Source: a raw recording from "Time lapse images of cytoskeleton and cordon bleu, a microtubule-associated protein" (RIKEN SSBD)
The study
The authors ask how microtubules affect condensate formation and actin assembly by Cobl (cordon-bleu), an actin nucleator, at epithelial junctions. They combine recordings of cells with cell-free assays of purified proteins.

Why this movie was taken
It is one of a set of TIRF assays comparing actin alone with actin plus full-length Cobl or its WH2-containing D5 fragment, with or without microtubules. Here 1 µM rabbit skeletal muscle actin (20% Alexa Fluor 488-labelled) was mixed as monomers with 100 nM FLAG-tagged full-length mouse Cobl, without microtubules; concentrations are from the general protocol. Grey shows actin only; Cobl is not visible. Room temperature, 0.5% methylcellulose; inactivated (NEM) myosin on the glass tethers filaments. Single panel, field 82 µm, 0.16 µm per pixel; 91 frames, 10 s apart, 0 to 15 min. The delay between mixing and the first frame is unknown. TIRF shows only actin near the glass. The file appears already background-subtracted (inferred) and is lightly smoothed, with one fixed contrast and no bleach or drift correction; brightness cannot be compared with other movies.

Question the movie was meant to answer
How does actin assembly proceed over time when full-length Cobl is present without microtubules?

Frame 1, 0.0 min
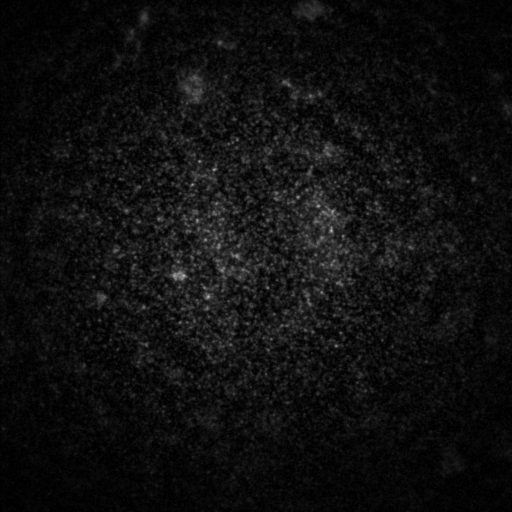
This is actin assembly rebuilt from purified parts: 1 µM actin monomers, a fifth of them fluorescent, with 100 nM full-length Cobl and no microtubules. Actin on its own starts filaments slowly, because dimers and trimers fall apart before a stable nucleus forms. Once a nucleus exists, the barbed end grows readily; at this concentration, published rates predict about 1.5 µm per minute. Cobl carries three actin-binding WH2 domains, and in other work it is thought to gather monomers into a nucleus, although how strongly the full-length protein does this varies with context. Inactivated myosin holds filaments at the glass and methylcellulose keeps them close to it, so the movie can separate two steps: how many filaments start, and how fast each one lengthens.

At this moment the actin near the glass is still almost entirely unpolymerized. It appears as fine speckle, probably monomers and very small oligomers diffusing or sticking briefly, and the stronger signal at the centre probably reflects uneven illumination. No filament is clearly resolved. A few hazy, micrometre-sized patches are probably actin aggregates or out-of-focus clusters; without a Cobl label, they cannot be called Cobl condensates. Nuclei too short to resolve may already exist.

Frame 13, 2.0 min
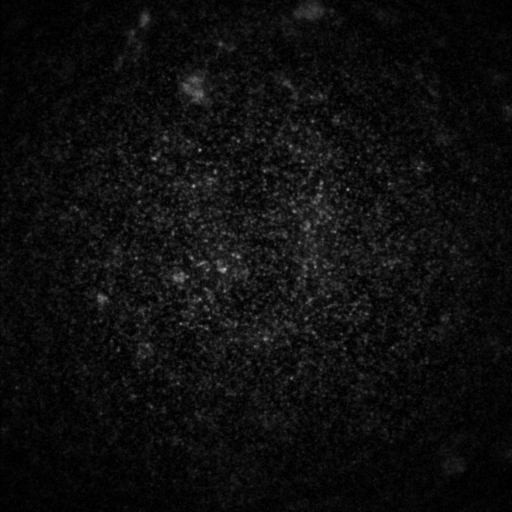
The actin is still in its lag phase as seen from the glass: almost no assembly is visible after two more minutes, so full-length Cobl has not produced a burst of filaments at the surface. Nuclei or short filaments free in solution would escape TIRF, so this does not show that nucleation itself is slow. A filament started at the first frame and growing at the expected rate would now be about 3 µm long, yet none is clearly resolved. One compact actin spot arrives left of centre by 0.7 min and stays to 2.0 min without lengthening; it is probably a small oligomer or aggregate that landed, or a stalled nucleus. A streak of roughly 2 µm beside it at 2.0 min could be a first short filament, but must persist and grow to count.

The hazy patches keep their places, so they are probably aggregates stuck to the glass rather than clusters drifting in solution. The central speckle dims slightly; with so little polymer visible, bleaching or a focus change is likelier than monomer depletion. An actin-alone movie with very little polymer dims in the same way.

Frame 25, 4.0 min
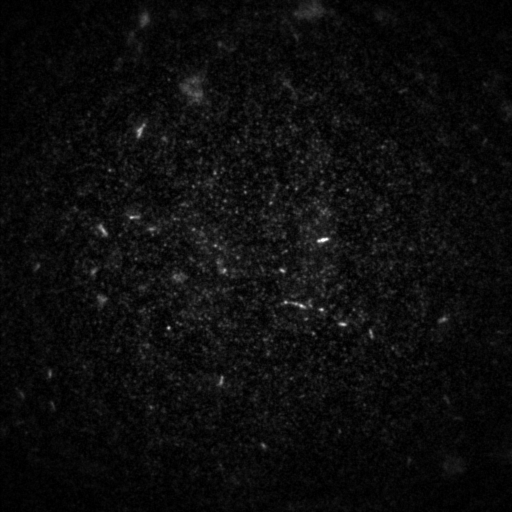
The actin has moved out of its apparent lag: filaments reach the glass from about 2.5 min, and by 4.0 min roughly 15 to 20 short ones are scattered across the field. Many are already 1 to 2 µm long when first seen. At the expected 1.5 µm per minute, a filament adds only about 0.5 µm in 20 s, so these probably nucleated and grew in solution before landing. The earlier "lag" therefore overstates the true nucleation delay.

Several bright rods appear for a moment and are then gone from that place, suggesting weak tethering. Below centre, a rod changes direction between 2.5 and 2.8 min, lies still at about 2 µm from 3.0 to 3.7 min, then spans about 4 µm from 3.8 min. The expected rate predicts 1 µm of growth while it lay still, and only about 0.25 µm in the 10 s of the jump, so it stalled and another filament then probably joined or overlapped it. With almost all the actin still unpolymerized, monomer depletion cannot explain this early stall; an end held at the glass is likelier. A shorter rod nearby holds its place from 3.3 min without clear elongation.

The brightest rods could be small bundles. The 2.0 min streak did not grow, so it does not count as a filament. Cobl's contribution needs the actin-alone comparison.

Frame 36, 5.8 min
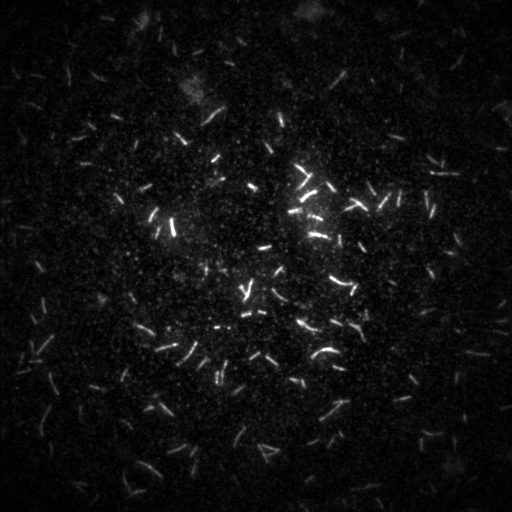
Actin assembly has moved into its fast phase: filaments near the glass rise from about 15 to 20 to well over 100, with the sharpest gain from 4.3 to 5.0 min. Most now measure 2 to 4 µm, so visible polymer has increased roughly tenfold, mainly through more filaments. New arrivals at 5.8 min are generally longer than those at 4.7 min, which supports growth in solution before capture. Their fairly similar lengths suggest that many nucleated within a short window, perhaps around 3 to 4 min, rather than being freshly made at the surface.

Many filaments shift or vanish within 20 s, so tethering remains weak and single-filament rates are unreliable. Right of centre, two filaments appear as a pair, then a continuous arc, then a pair again: contact, not proven annealing. The V and Y shapes are probably crossings too, since no branching factor was added. Central filaments look brighter largely because illumination is stronger there, weakening my bundle suggestion. Whether Cobl raised nucleation still needs the actin-alone comparison.

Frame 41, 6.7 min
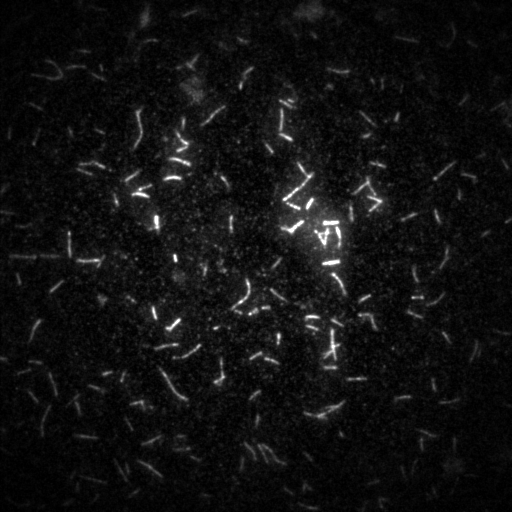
Actin is now gaining polymer more gradually: the number of filaments at the glass rises only modestly after the earlier surge, while the longest reach about 6 to 8 µm. Some of these appear at near full length within 10 s, so landing and rearrangement still supply much of the gain.

Several filaments, however, hold their place throughout, including one of nearly 5 µm above and left of centre, and they barely lengthen. At the expected rate they should have added over 1 µm. My note at 5.8 min was therefore too pessimistic: a tethered subset can be followed. Ends pinned by myosin or out of the evanescent field are the simplest cause, because landed filaments in the companion actin-alone movies also often hold their length. Monomer depletion could now add to it. Barbed-end interference by Cobl is not needed, though not excluded.

Right of centre, filaments crowd into a star-like clump by 6.5 min, then spread into distinct rods by 6.7 min, arguing against a stable Cobl-linked bundle. Just above, separate pieces align into one long line that persists for 10 s, possible annealing but still unproven.

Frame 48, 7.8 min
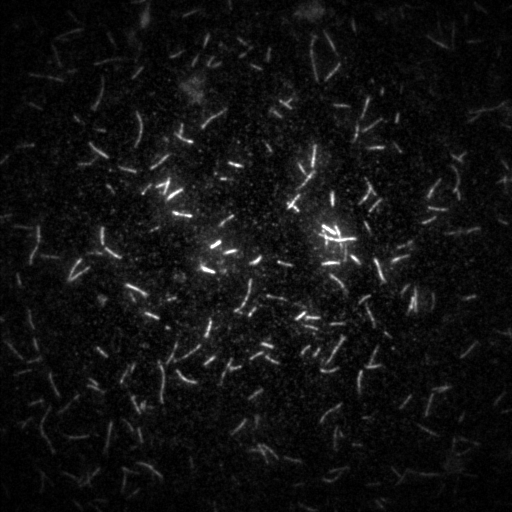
Actin polymer near the glass is still increasing, but mainly by capture: filaments become moderately more numerous, especially toward the edges of the field, while most remain 2 to 5 µm long. The tethered subset has nearly stopped lengthening. At least five filaments hold their places with no measurable gain, including the curved one of about 6 µm in the upper left, although the expected rate predicts 1.7 µm. One in the lower left gains about 3 µm at once, too much for simple growth, so another filament probably aligned with it. Monomer depletion may contribute, but filaments here stalled from the time the first ones landed, so pinned or blocked ends remain the simpler reading.

Just below centre, a curved filament swings its upper end while its lower end stays put, as expected for single-point tethering. The possible annealed line comes apart at 7.0 min: its lower half pivots away and a gap remains to 7.8 min, so it was separate filaments touching, not annealing. Below it, filaments keep regrouping at one spot, perhaps a stickier patch of glass, so this is not evidence of Cobl bundling.

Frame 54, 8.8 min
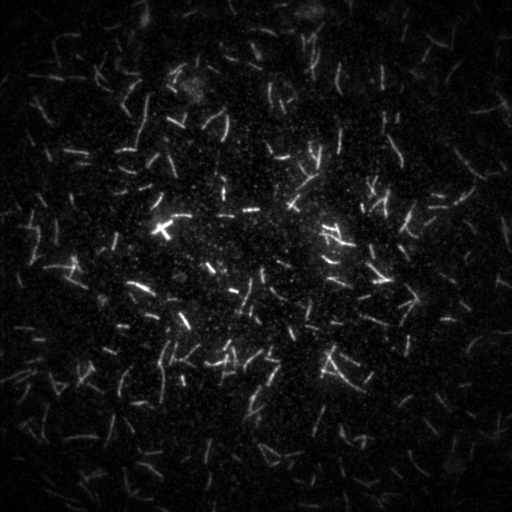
Actin is still adding polymer near the glass at a steady pace, with total visible filament length up by about a quarter within the minute. Most of this comes from filament capture and regrouping, because growth of the traceable filaments stays below detection. The curved filament just below centre holds its roughly 5.5 µm for the whole minute, although the expected rate predicts 1.5 µm of growth. In the upper left, a filament lengthens by about 3 µm, too much for ordinary elongation, so another probably lies end to end with it. Pinned or blocked ends fit; monomer depletion alone fits less well while so much polymer is still arriving.

Filaments increasingly meet in crossings and angular networks. Below and right of centre, an A-shaped group forms by about 8.3 min and persists; left of centre, a bright cross appears only at 8.8 min, so it was captured or assembled from existing filaments.

My view of the clump right of centre as merely regrouping was too strong: its core persists all minute while one member bends. Its filaments stay distinct rather than merging into a parallel bundle. Shared tethering or entanglement could hold them; Cobl cross-linking cannot be tested without a Cobl label.

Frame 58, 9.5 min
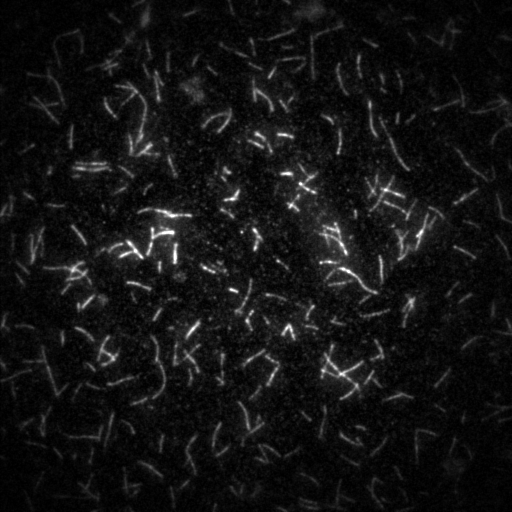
Actin near the glass is still gaining filaments modestly, and the sudden length changes again point to whole filaments landing or joining rather than subunit-by-subunit growth. Above and right of centre, a filament of about 6 µm gains 3 to 4 µm within 10 s at 9.0 min, then holds near 10 µm. That jump is far faster than elongation; end-to-end annealing is possible, but so is overlap or a free segment settling into the evanescent field. Left of centre, a 3 µm filament holds its length until 9.3 min, then becomes part of a roughly 8 µm kinked line, probably through another filament touching it. The curved filament just below centre still shows no measurable growth.

The bright cross I described as captured or assembled was only a brief contact: one rod remains by 9.0 min, then pivots. Two parallel filaments at left lie about 0.8 µm apart, too far for direct Cobl cross-linking. The groups right of and below-right of centre persist, but as distinct filaments, so shared tethering or entanglement still suffices.

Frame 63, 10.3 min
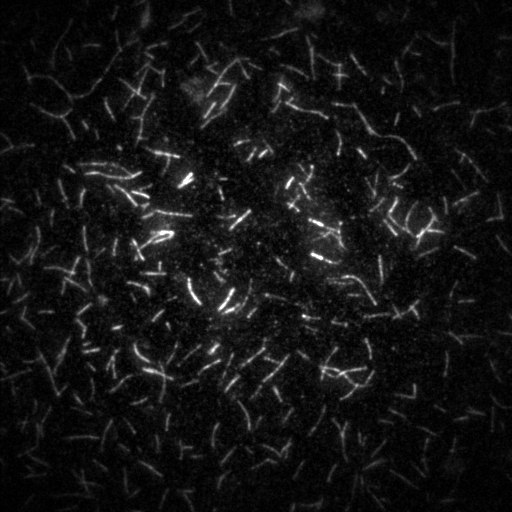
Actin near the glass is still accumulating, with somewhat more filaments, especially toward the edges, and long outlines made by existing filaments meeting. Above and right of centre, the roughly 10 µm filament is joined to neighbours by 10.3 min in a kinked line of about 17 µm; subunit addition would supply only about 1 µm. A single actin filament bends gently over a persistence length near 10 µm in other work, so sharp bends probably mark contacts or tether points, though annealing remains possible.

The 8 µm kinked line left of centre straightens by 9.7 min into a line of about 6.5 µm that keeps its place to 10.3 min. This is twice the 3 µm filament that stood there, so the contact was not simply undone. The newcomer, itself about 6 µm, may have taken the old filament's place, or the two may have annealed; the old stretch is no brighter than the rest, which argues against overlap along its whole length. The parallel pair at left bows apart to about 1.5 µm, arguing further against cross-linking. The curved filament below centre still shows no clear growth.

Right of centre, a short, bright stretch on a thinner filament persists from 9.7 min. It could be two overlapping filaments, so small bundles are not excluded, but a stretch lying closer to the glass would also look brighter.

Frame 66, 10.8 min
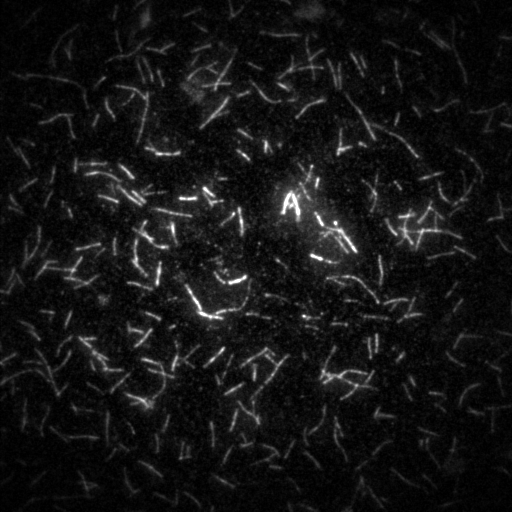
Actin at the glass changes arrangement faster than amount over these 30 s: filament number is similar and traceable filaments show no measurable growth. Total visible filament length still rises by a few per cent, so net assembly has not stopped. The roughly 17 µm line above and right of centre now separates into two filaments of about 8 to 9 µm, one leaving the other's side, so its main bend was a contact rather than annealing.

Just below centre, a rod keeps its roughly 4 µm length while apparently pivoting by stages. It lies along the lower end of the curved filament, then meets the straight one to its left, making a U-shaped line by contact.

Between 10.5 and 10.7 min, an unusually bright, thick clump appears right of centre and opens into an A shape by 10.8 min. That is too fast for local growth, so pre-formed filaments probably landed together, some perhaps bundled. Below it, a short bright stretch stays bright as its filament swings, which favours overlap or a small bundle over mere height differences. Whether Cobl joins these filaments remains unknown.

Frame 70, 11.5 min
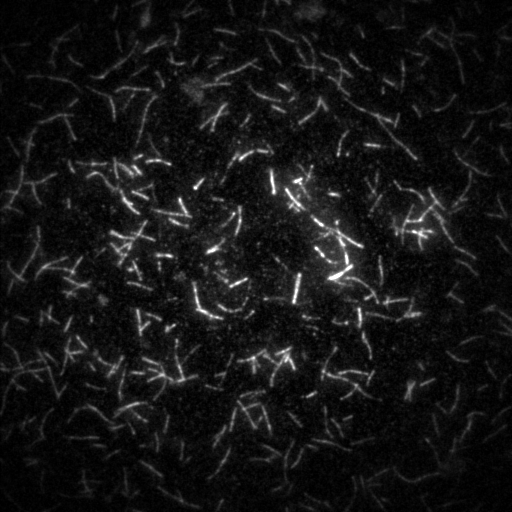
Actin near the glass exchanges contacts faster than it adds polymer, but it is still adding. Filament number rises only slightly and total visible length by about 8%, mostly through landing filaments, while a stationary filament of about 6 µm left of centre shows no measurable growth, although the expected rate predicts about 1 µm. Capture therefore continues while landed ends stay stalled, as pinned or blocked ends would predict.

The A-shaped group unfolds into a bent line by 11.0 min, then separates by 11.3 min into two rods of about 4 to 5 µm. This weakens my suggestion of bundling there: the filaments met but did not stay joined. Below centre, the U briefly becomes a smooth line at 11.2 min, then its curved member detaches by 11.5 min. Above and right of centre, the two long filaments also realign and split again.

Bright rods still arrive within 10 s, including a thick one right of centre at 11.5 min, so capture of pre-formed filaments continues. It could be a small bundle. Reversible contacts need no Cobl cross-linking, though weak or brief linking cannot be excluded.

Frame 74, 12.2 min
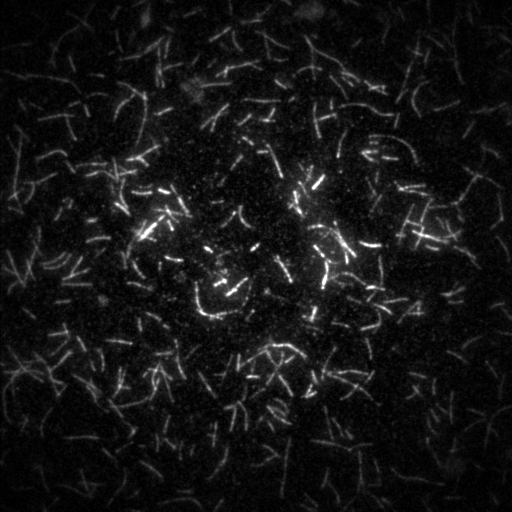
Actin is still slowly gaining polymer at the glass, with total visible length up by about 6%, and it is mechanically restless: filaments swing about their tethers and trade partners while their own length stays constant. The stationary, roughly 5 µm filament at lower left shows no measurable gain. Above and right of centre, the lower long filament loses its straight path and reappears as a curve of similar length ending at the same lower point, probably a swing about one tether.

Below centre, the curved filament rejoins the U by 11.7 min and the line, about 16 µm long, stays continuous through 12.2 min. My 11.5 min reading of a finished detachment was premature; repeated contact now fits, and annealing remains possible. Lower down, separate rods align within 10 s into an 11 µm arc, far too fast for subunit addition.

The thick rod right of centre stays bright as it rotates until at least 12.0 min, and another appears left of centre at 12.2 min. Small bundles or overlaps are plausible, but Cobl's role in them is untested here.

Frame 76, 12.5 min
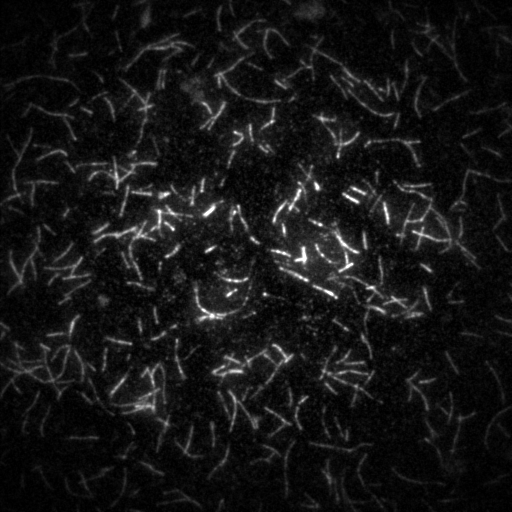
Existing actin filaments keep changing partners faster than they could grow. Twenty seconds would add only about 0.5 µm at the expected rate; the stationary filament at lower left shows no clear gain, but so short an interval tests elongation poorly. Filament number changes little, and total visible polymer rises only slightly.

The 11 µm arc below centre comes apart by 12.3 min, confirming contact rather than annealing. The thick rod I suggested as a small bundle left of centre opens into crossing rods over the same 10 s, so it was probably a brief overlap. Right of centre, a new bright cluster at 12.3 min likewise spreads into distinct rods by 12.5 min. Just below it, two rods line up end to end over about 10 µm with a visible gap: alignment alone can mimic one long filament.

The U is the exception: its left arm bends and recovers while the line largely persists, and another filament touches its base. Annealing or shared tethering both fit, and Cobl linkage remains untested.

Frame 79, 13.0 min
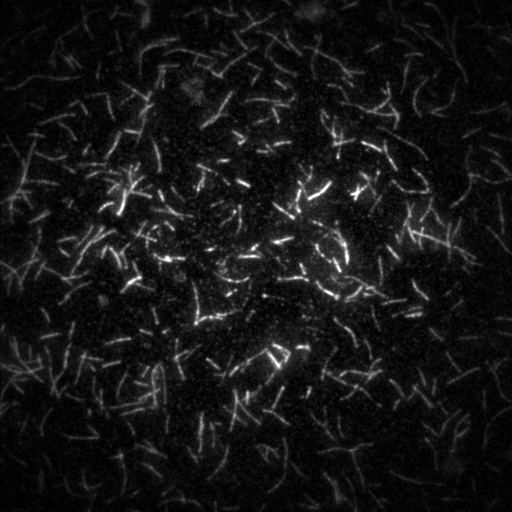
Actin is still accumulating slowly at the glass, with total visible length up by about 3 to 5% at a similar filament count, while tethered filaments keep swinging and exchanging contacts. The U below centre now gives its best clue: its smooth lower-left bend persists at 12.7 min, then becomes a sharp corner by 12.8 min and stays so at 13.0 min, as its right arm fades. A continuous filament would resist so tight a bend, so the left arm and base are probably separate filaments touching. This weakens annealing at that corner, although a break or a kink pinned by myosin is possible.

Just above centre, two filaments keep their upper ends in place while their lower ends swing together and apart, as expected for single-point tethering. The right one loses its lower extension by 12.7 min, leaving a separate rod, so that extension was another filament.

Left of centre, rods gather into a star-like clump by 12.8 min and are still rearranging at 13.0 min. Shared tethering or crowding suffices; Cobl linkage remains untested.

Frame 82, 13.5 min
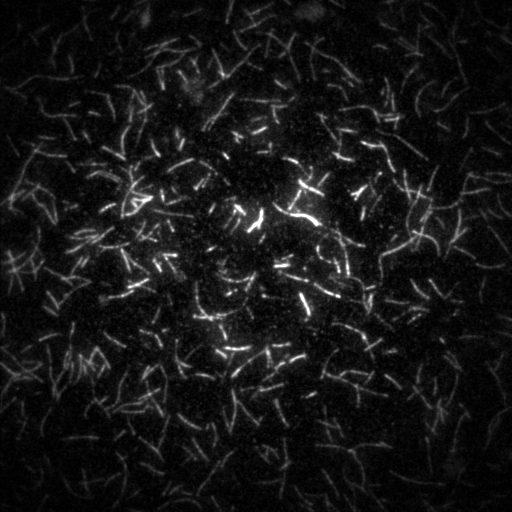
Actin at the glass takes a further step up: total visible filament length rises by about 7% in 30 s, with the mean actin signal rising too, so assembly and capture have not levelled off. Tethered filaments meanwhile swing and swap contacts. Thirty seconds of expected growth would add only about 0.75 µm to each, so this interval again tests elongation poorly.

The U below centre corrects my last note. Its sharp corner persists at 13.2 min but is a smooth bend again by 13.3 min, and its right arm is clearer. A separate short rod lies across the base at 13.5 min and may have helped make the apparent corner. A continuous, possibly annealed filament is therefore plausible again, though still unproven.

Right of and above centre, bright rods form a zigzag by 13.2 min. A lower rod of roughly 4 µm then appears to swing about its contact, completing an 8 µm curve by 13.5 min. A thick Y-shaped pair appears near centre within 10 s, probably pre-formed filaments landing together. The star-like clump at left persists but now encloses a triangle, so its members remain distinct and mobile. None of this requires Cobl linkage.

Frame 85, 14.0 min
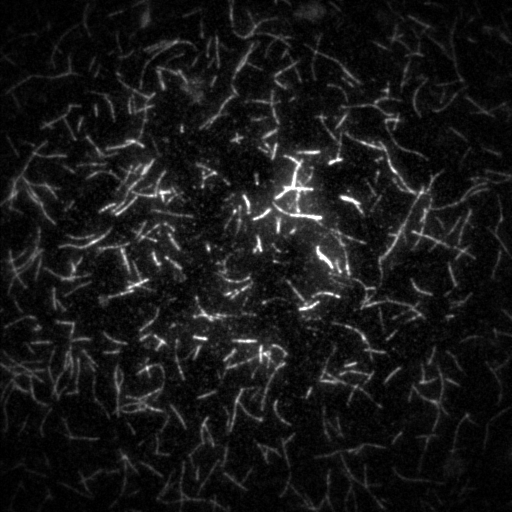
Actin is still gaining slightly at the glass, by about 3% in total visible length, while tethered filaments rearrange quickly. A stationary filament of about 7 µm left of centre shows no measurable growth, though 30 s would add only about 0.75 µm.

Right of and above centre, the lower part of the 8 µm curve swings up into a smooth arc at 13.7 min and returns by 13.8 min, as its upper-left end stays near one place. Single-point tethering with thermal motion fits. More rods then join this group into a ladder-like network by 14.0 min. Farther right, existing filaments align into a line over 10 µm long, far beyond what growth could supply.

The thick Y near centre splits into separate rods by 13.7 min, so it was a passing contact. The triangle in the left clump also opens. Below centre, the U loses its right arm by 14.0 min and its base straightens, with a sharp left corner again; this weakens my renewed case for annealing, without excluding a flexible free end swinging away. Cobl linkage remains untested.

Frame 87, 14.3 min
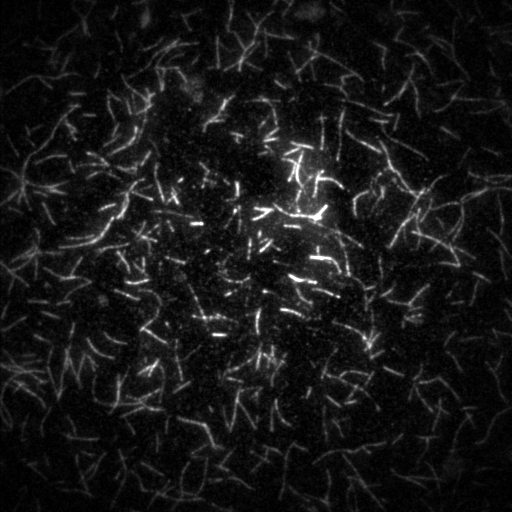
Actin at the glass now holds nearly level: neither total visible filament length nor overall signal rises clearly over these 20 s, the first sign of a plateau, while existing filaments go on changing contacts. The stationary filament left of centre, roughly 6 to 7 µm long, again shows no measurable growth, though 20 s would add only about 0.5 µm.

Right of and above centre, the ladder-like network collapses into a tight tangle by 14.2 min, then opens into distinct rods by 14.3 min. Its lower curve persists and gains a short, bright side rod, probably by contact. Just below centre, another curved filament gains an upright arm of about 5 µm by 14.2 min. By 14.3 min a separate rod stands above a gap there, so that was probably contact too. At left, rods align into a line of about 17 µm.

The former U's left arm bends smoothly into its base at 14.2 min, but is straight and appears to cross it at 14.3 min, favouring two filaments over annealing. Reversible contacts still require no Cobl cross-linking.

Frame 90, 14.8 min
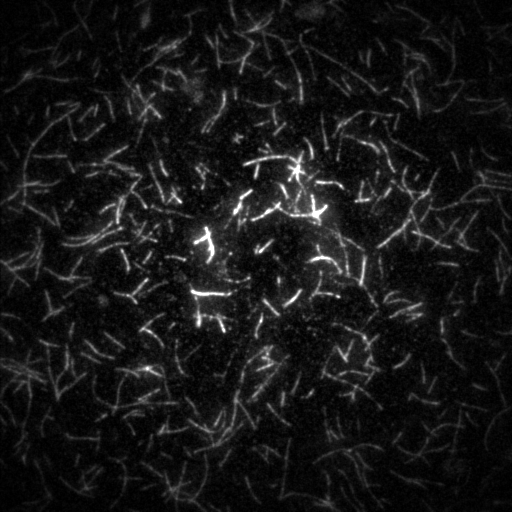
Actin remains near its plateau at the glass: filament number is similar, while pre-formed filaments keep landing and exchanging contacts. The stationary filament left of centre is still about 6.6 µm long, although 30 s of expected growth would add only about 0.75 µm.

Just left of centre, a thick rod of nearly 6 µm appears within 10 s by 14.5 min, opens into two almost parallel filaments by 14.7 min, then splays into a bent fork by 14.8 min. Its filaments probably landed together; they stay in contact but pivot, so any link is flexible, and overlap or shared tethering suffices. Below it, another bright rod of about 6 µm arrives by 14.7 min and barely changes length.

Above and right of centre, the tangled rods form a small triangle, then converge into a star. A nearby rod gains about 2 µm as it meets the star, too fast for subunit addition.

The 17 µm line at left now resolves into an upper piece and two side-by-side lower filaments, supporting alignment rather than annealing. Cobl's role still needs the actin-alone comparison.

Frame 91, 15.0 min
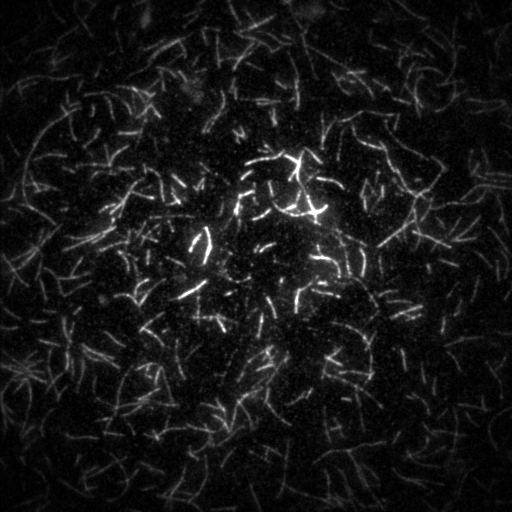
Actin ends the movie near its plateau: filament number is similar over the last 10 s, and the filaments still swing and swap contacts.

Left of centre, the fork comes apart as its shorter arm, about 3 µm long, separates from the bent filament, so its members were only loosely associated. Below it, the bright 6 µm rod tilts by roughly 35° at similar length. Above and right of centre, the star opens into a Y that meets the group below, while that group's zigzag splits into a separate rod and a smooth arc. The filament I called stationary at left now tilts, at about 7 µm, so it is only partly held; 10 s is too short to judge growth.

Overall, slow appearance gave way to a surge near 4 to 6 min, then continued capture that levelled off only from about 14 min. Monomer depletion may explain the late levelling, but not why landed filaments stalled from the start; ends pinned at the glass are likelier for that. No contact here requires Cobl cross-linking, and only the actin-alone comparison can show whether Cobl increased nucleation.

